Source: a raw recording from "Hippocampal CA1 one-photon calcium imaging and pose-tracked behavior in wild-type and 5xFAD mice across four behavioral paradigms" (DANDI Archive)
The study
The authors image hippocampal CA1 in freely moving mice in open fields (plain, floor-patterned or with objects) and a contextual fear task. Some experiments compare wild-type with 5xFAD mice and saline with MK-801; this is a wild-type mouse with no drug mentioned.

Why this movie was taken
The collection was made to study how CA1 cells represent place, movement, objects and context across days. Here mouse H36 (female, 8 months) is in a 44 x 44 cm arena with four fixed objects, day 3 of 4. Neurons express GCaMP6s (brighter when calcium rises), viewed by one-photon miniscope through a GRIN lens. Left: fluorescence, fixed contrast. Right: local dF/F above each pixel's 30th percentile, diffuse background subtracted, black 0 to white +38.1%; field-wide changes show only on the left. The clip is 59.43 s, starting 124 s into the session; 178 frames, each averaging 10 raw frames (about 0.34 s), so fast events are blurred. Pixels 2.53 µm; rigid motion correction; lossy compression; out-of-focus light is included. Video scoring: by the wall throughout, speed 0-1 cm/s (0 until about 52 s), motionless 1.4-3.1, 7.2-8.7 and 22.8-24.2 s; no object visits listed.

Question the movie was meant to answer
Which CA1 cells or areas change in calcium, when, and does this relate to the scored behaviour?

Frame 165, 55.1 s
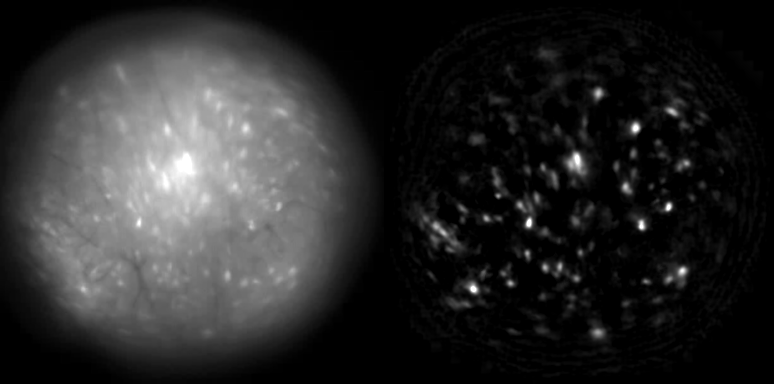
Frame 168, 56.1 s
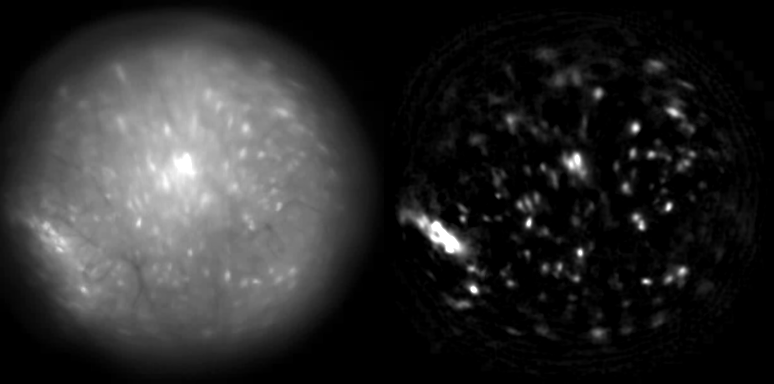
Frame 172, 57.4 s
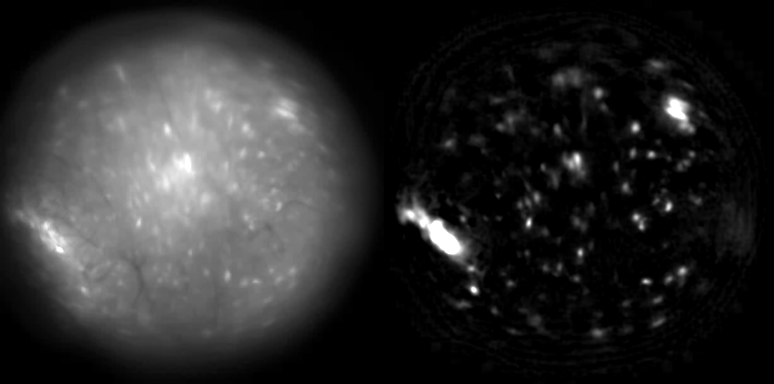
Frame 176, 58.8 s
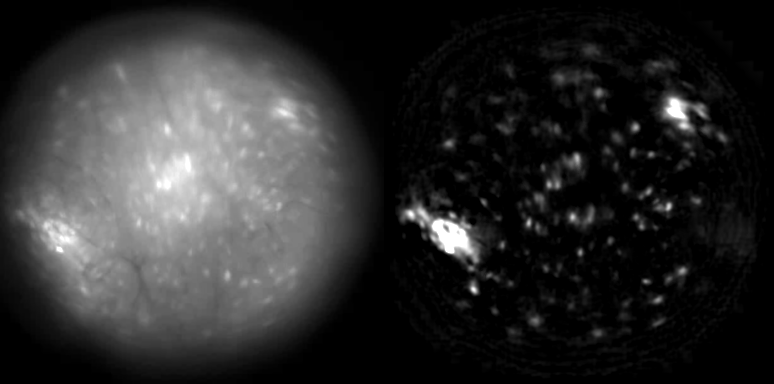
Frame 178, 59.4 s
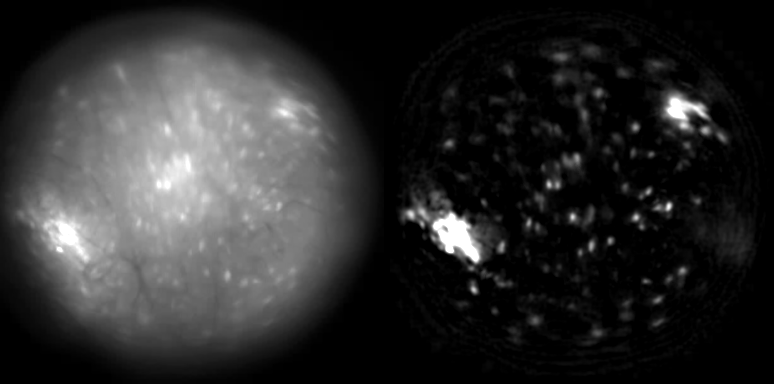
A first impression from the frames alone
Regional, growing calcium event with stepwise inward recruitment, unlike ordinary scattered firing. Seen: oblique profiles at the margin are modest at 55.1 s, merge at the dF/F ceiling by 56.1 s, turn mottled at 58.8 s, and are larger and still bright at 59.4 s with raw fluorescence clearly raised. Most central somata do not follow. Established: one burst in one cell cannot give a signal over 100 µm across that keeps growing for 4 s, and confined slow calcium waves are described in CA1 with viral synapsin-driven indicators (PMC11265795). Inference: this may be such an abnormal wave, which would also contaminate place-cell analysis if not masked. The inward jump after slow creep fits a steady front poorly, so recruitment may be saltatory, with a threshold in each patch. Serial bursting, astrocytes or a local seizure-like event remain possible.

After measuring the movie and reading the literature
Slow calcium patches flare in mouse hippocampus
In one healthy mouse's hippocampus, a patch of tissue about 200-300 micrometres across lit up, held for about two seconds and then jumped outward, and flare-ups of similar extent occurred in a clip from the day before, resembling a known side effect of virus-delivered calcium sensors although steady travel across the tissue was not demonstrated.

Limits first. This is one event in one 59 s excerpt that stops before the event ends. No low-expression control, field potential or cell-type marker exists here, so cause and mechanism are untested. The test of an ordered front came out null (20 spots, p 0.19-0.36).

What is seen is solid. For 54 s CA1 shows scattered single-cell flashes; no 38 µm disc is more than 52% filled before f160. From about 55 s a strip at the left margin brightens as a unit, reaching about 23,000 µm² above +20% by f170, holds for about two seconds, then grows to about 33,000 µm². Its half-maximum edge stays at 53-70 µm through f175 and then moves to 102-118 µm. This edge does not depend on amplitude, so one brightening source in scattering tissue does not explain it; 7 of 20 spots rise only at f175 or later. Shift is 0.1 px or less. Averaging could hide rhythm and sharpen the jump, but not create the patch.

The first reader's account needs correcting. The start was fast, not a creep. The centroid moved only 35 µm, so the patch grew more than it travelled. A second resolved patch rose about 680 µm away. A field-wide glow preceded both, but glows of similar size occur in H26 and H09 without patches, so it is not evidence for the event.

Other clips support recurrence in this mouse, but not travel. On day 2 there are nine patch events; four lie away from the rim, five could be rim light. I first took two of them as one patch moving at 17 µm/s; a kymograph shows two stationary patches with a dark gap between, so I withdraw that. H33 shows one diffuse drifting edge glow (about 10 µm/s, unresolved). H02 shows small clusters of bright cells. H26 and H09 show none, but their signals are too weak at this threshold to count as true negatives.

The nearest paper I opened is PMC11265795: microwaves after synapsin-driven viral indicators, 200-300 µm, 5-25 µm/s, plateau-like. Size, plateau, mean edge advance and titre fit; promoter, injected volume, weak translation and the fast final jump do not. I put this explanation at about 50% and physiological co-activation of neighbours at about 25%. What is left as new is at most a CAG, one-photon, freely moving example in one mouse.

The record read mentions no such events and no source paper was found. Playing the raw sessions past 59.4 s and across all four days is the decisive next check.

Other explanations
(1) Physiological co-activation of neighbouring neurons plus neuropil, about 25% (raised, because patches are mostly stationary and recur in fixed regions). For: speed goes from 0 to 1 cm/s at about 52 s, before the event; small cell clusters also light up in H02. Against: the filled disc (0.79-1.0) is never approached in f1-159; one clip and one onset, so timing is weak.
(2) Local seizure-like event or spreading depolarisation, about 10%. For: two resolved patches, rapid growth. Against: no field-filling wave, other cells keep their scattered activity. 0.34 s averaging would hide fast rhythm, and the ending is not seen.
(3) Astrocyte calcium, about 8%. CAG is not neuron-specific (established knowledge). Against: cell-sized spots with separate abrupt onsets. No marker.
(4) Optical artefact for the main left patch, about 7%. Against: shift at most 0.1 px, amplitude-independent edge moves, 7 of 20 spots rise late. Contrast falls slightly, so not zero. For the right-edge glow here, 5 of 9 day-2 events and the H33 glow, out-of-focus light from cells beyond the plane or rim is quite possible.

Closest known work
Nearest: PMC11265795 (opened), CA1 microwaves after AAV-synapsin GCaMP/R-CaMP. Same: CA1, AAV GCaMP6s, 1x10^13 titre, 200-300 µm, plateau-like, neighbouring cells recruited. Differs: two-photon, synapsin promoter, events that travel across the field; here CAG, one-photon, freely moving, 8-month mouse, mostly growing or stationary patches. The authors say other promoters are not excluded. Left as new: at most a CAG, one-photon, freely moving example in 1 mouse.
PMC4770289 (opened): kainate, freely moving mice, CA1 microendoscope. Same: one-photon calcium spread. Differs: drug-induced, field-wide flashes, then a wave raising global fluorescence 218%; ours is local.
PMC6418290 (abstract only): epileptiform photometry without spatial information.
PMC8775446 (abstract only): CA1 miniscope place-cell study; no waves in the abstract.

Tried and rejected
Day-2 travelling wave at about 17 µm/s: rejected by the path kymograph, two separate stationary patches with a dark gap.
Spot-onset order: not significant with 25 spots or 20 cleaned spots.
Field-wide glow as part of the event: not supported; similar rises in H26 and H09 without patches.
Difference map without removing the global rise: joined half the field into one object.
Largest-area detector without a strict mask: counted bright rims; replaced by the disc-fill detector, which still admits rim events in H36 day 2.
Counting detector frames as repeats (65 in H36 day 2, 62 in H33, 26 in H02): misleading, replaced by events of 3 frames or more (9, 2, 2).
Central brightening at f164-168: peaked at f166 and decayed, unlike the margin.
Averaging or excerpting as cause: averaging 10 raw frames can merge fast bursts into a plateau and blur a fast front into a jump, and sets the 0.34 s limit on onset times; it cannot make a patch that is absent for 54 s. The 30th-percentile baseline and background subtraction affect only the right panel; I used the left. Ending at 59.4 s hides duration, final size and recovery.

